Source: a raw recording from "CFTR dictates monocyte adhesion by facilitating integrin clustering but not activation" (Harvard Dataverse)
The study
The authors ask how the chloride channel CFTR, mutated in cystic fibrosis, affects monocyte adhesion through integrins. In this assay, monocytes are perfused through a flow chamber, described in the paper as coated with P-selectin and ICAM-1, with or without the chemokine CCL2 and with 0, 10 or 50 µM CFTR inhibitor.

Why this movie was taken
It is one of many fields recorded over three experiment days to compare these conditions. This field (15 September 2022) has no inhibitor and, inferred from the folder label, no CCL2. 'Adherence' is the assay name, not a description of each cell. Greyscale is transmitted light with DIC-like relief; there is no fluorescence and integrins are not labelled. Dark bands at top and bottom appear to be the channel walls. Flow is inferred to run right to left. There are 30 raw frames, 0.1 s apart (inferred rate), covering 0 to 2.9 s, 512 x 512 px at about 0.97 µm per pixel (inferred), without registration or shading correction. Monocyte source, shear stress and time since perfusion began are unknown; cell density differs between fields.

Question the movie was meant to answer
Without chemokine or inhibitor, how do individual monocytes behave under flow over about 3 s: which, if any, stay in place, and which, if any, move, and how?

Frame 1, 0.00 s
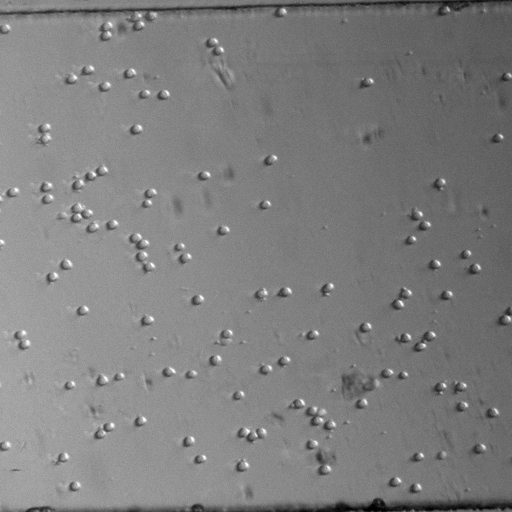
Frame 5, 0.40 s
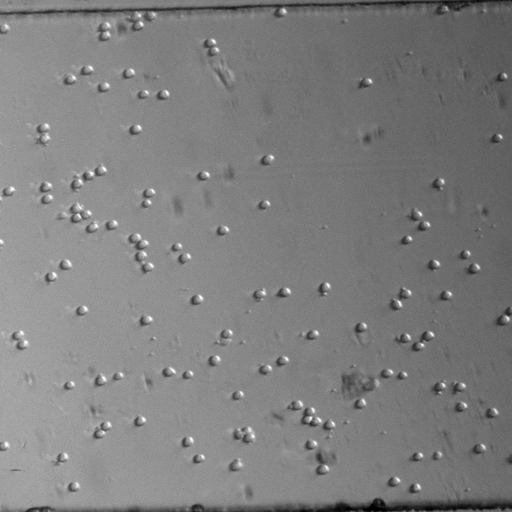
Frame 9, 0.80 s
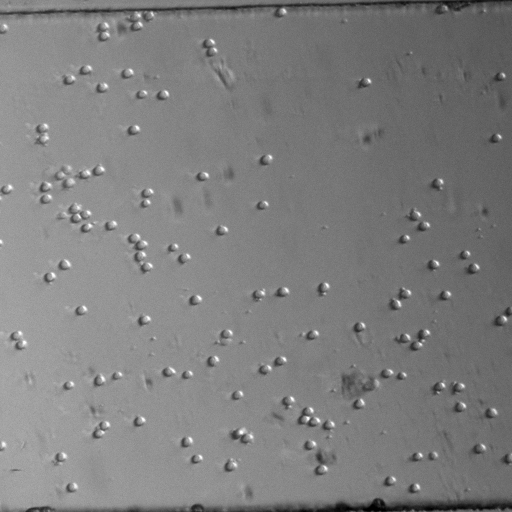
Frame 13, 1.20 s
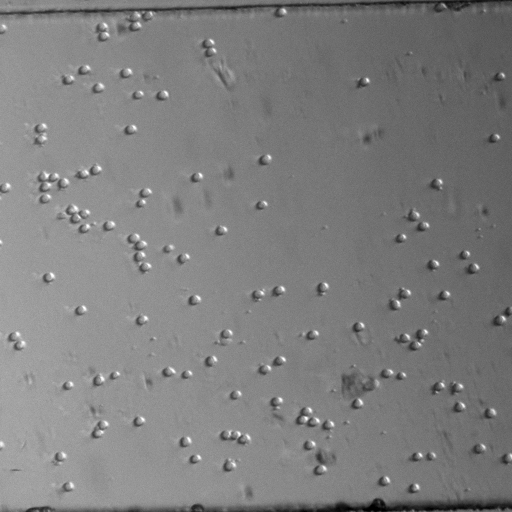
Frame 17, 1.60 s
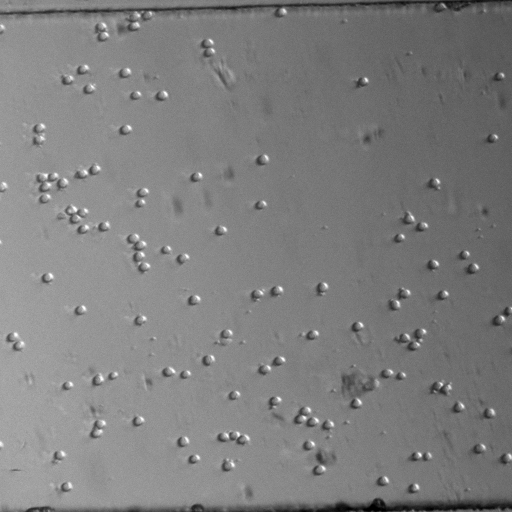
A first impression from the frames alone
A monocyte riding over its neighbour moves far too slowly to be a loose cell lifted into the flow. From about 0.3 to 0.9 s one trio cell overlaps its neighbour, looks brighter as if at another height, and advances only about 12 µm, then settles on the downstream side. Free cells near this surface stream at about 1 mm/s, so an unheld cell raised partly above its neighbour should be gone within one frame. The slow crossing is therefore better evidence for cell-cell bonds (or a retained surface tether) than collision alone. The estimate is from contact sheets, and true height is inferred from overlap and contrast.

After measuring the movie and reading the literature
A held monocyte clambers over its slower neighbour
In one collision, a white blood cell rides partly over a slower neighbour for about half a second and probably comes down in front, slowly enough that something must be holding it, but whether that is the usual grip on the floor or a bond to the other cell was not tested.

The deciding test, blocking cell-cell bonds or viewing from the side, cannot be run on these movies. What follows is one event in one trio.

Monocytes on a P-selectin/ICAM-1 floor roll slowly and in steps, so faster cells run into slower ones. Here the rear cell C comes alongside B and then slides onto A. Between f4 and f9 the C-A distance falls from 9.1 to 4.2 px, against summed radii of about 9-10 px. This holds with fixed or free radii, and forbidding overlap worsens the fit in 6 of 6 frames while the touching pair A-B stays near 10 px. Projection alone cannot give height; stacking by about 7-8 um is inferred for stiff cells, and deformation remains possible. Drift and repeated frames are excluded. Brightness and halo are optical and do not show height.

The reader's numbers need correction. C hops 10.8 px, is held for 0.5 s at about 15 um/s, then, if it is the front cell in f10, hops 10.7 px. That last identity is not certain: A hopping ahead while C takes its place needs smaller steps, and cell size and contrast do not decide. A's continuing track favours C in front (about 80%).

The argument that C is held survives as inference. One free particle moved about 0.87 mm/s, so a raised unheld cell should leave within a frame. Shear was not measured.

The preference for cell-cell bonds is not established. Isolated cells also hop and are caught again: 43 of 302 tracks by at least 2 px, 10 of 302 by at least 4 px. On P-selectin, trailing tethers 2-30 um long bear load and release forward jumps when they break (PMC4928115), so floor tethers can reach a lifted cell. Against this simple view, C's hops exceed the largest of the 302 isolated tracks (8.3 px) and published jumps of about 2 um. Greater drag on a raised cell might explain that; so might a cell-cell bond giving way. I leave cell-cell bonds at 25%.

A held partial stack recurs in 1 of 5 other movies (field 6, one event, no completed crossing). The inspected sites of the other four, including CCL2 and inhibitor, showed no clear one, but slow stacks could be missed, so no frequency or drug effect is claimed.

The source paper could not be opened; the record's abstract does not mention this. What is left as new is a timed example of a monocyte riding over a slower one, an ordinary collision during stepwise rolling, with the molecule that holds it unknown.

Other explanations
1. Cell-cell bonds (L-selectin/PSGL-1 or other) hold the rider, about 25%. For: C overlaps A throughout the held phase; its hops are larger than those of isolated cells; such bonds are known between neutrophils. Against: floor tethers suffice; C leaves without visibly dragging A. Deciding test (blocking) cannot be run.
2. No bonds, only mechanical blocking by A and B, about 5%. For: both obstruct C. Against: a cell raised 7-8 um in flow near 1 mm/s should clear in tens of ms (inferred; shear unknown).
3. No elevation, only squeezing or deformation seen in projection, about 10%. For: no side view; f9 radii shrink slightly (4.6 and 4.4 px). Against: non-overlap fits are worse in 6 of 6 frames.
Separate question of identity, not of cause: A hops ahead and C drops into its place, about 20%. For: smaller steps. Against: A's track continues in the sharp rear cell.
Drift, splice or duplicate frames: under 2%.

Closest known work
Nearest opened: PMC4928115 (passages). Neutrophils on P-selectin form 2-30 um load-bearing tethers and make forward microjumps when one breaks. Same: hold and hop on P-selectin. Differs: mouse neutrophils, 10 dyn/cm2, side view, single cells. Left as new: only a timed example of one monocyte riding over a slower one.
PMC8230032 (opened, passages): tether jumps of about 2 um; its reference list includes Walcheck 1996 (neutrophil-neutrophil L-selectin/PSGL-1 interactions on P-selectin) and Kunkel 1998 (secondary capture), neither opened. Same: known cell-cell bonds under flow. Differs: no timed riding found.
PMC3281875 (opened, passages): tumour cells collide with adherent neutrophils, form transient aggregates and detach. Same: collision and hold. Differs: other cell type, firmly adherent partner.
PMC5820395 (opened, passages): L-selectin review; nothing on riding in passages read.

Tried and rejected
Blob tracking loses C in the merged cluster; replaced by sphere fits. First pair fits were mostly poor (R2 down to 0.26) and not used; refits in a check have R2 0.53-0.84. Cell radius and contrast as identity markers: uninformative. Brightness and halo as height cues: rejected. Rolling speed of clustered versus isolated cells: inconsistent between movies and contaminated by stationary debris, no claim. Lost tracks near neighbours: mostly detector noise, not counted. CCL2 and inhibitor movies searched for stacks: none clear.

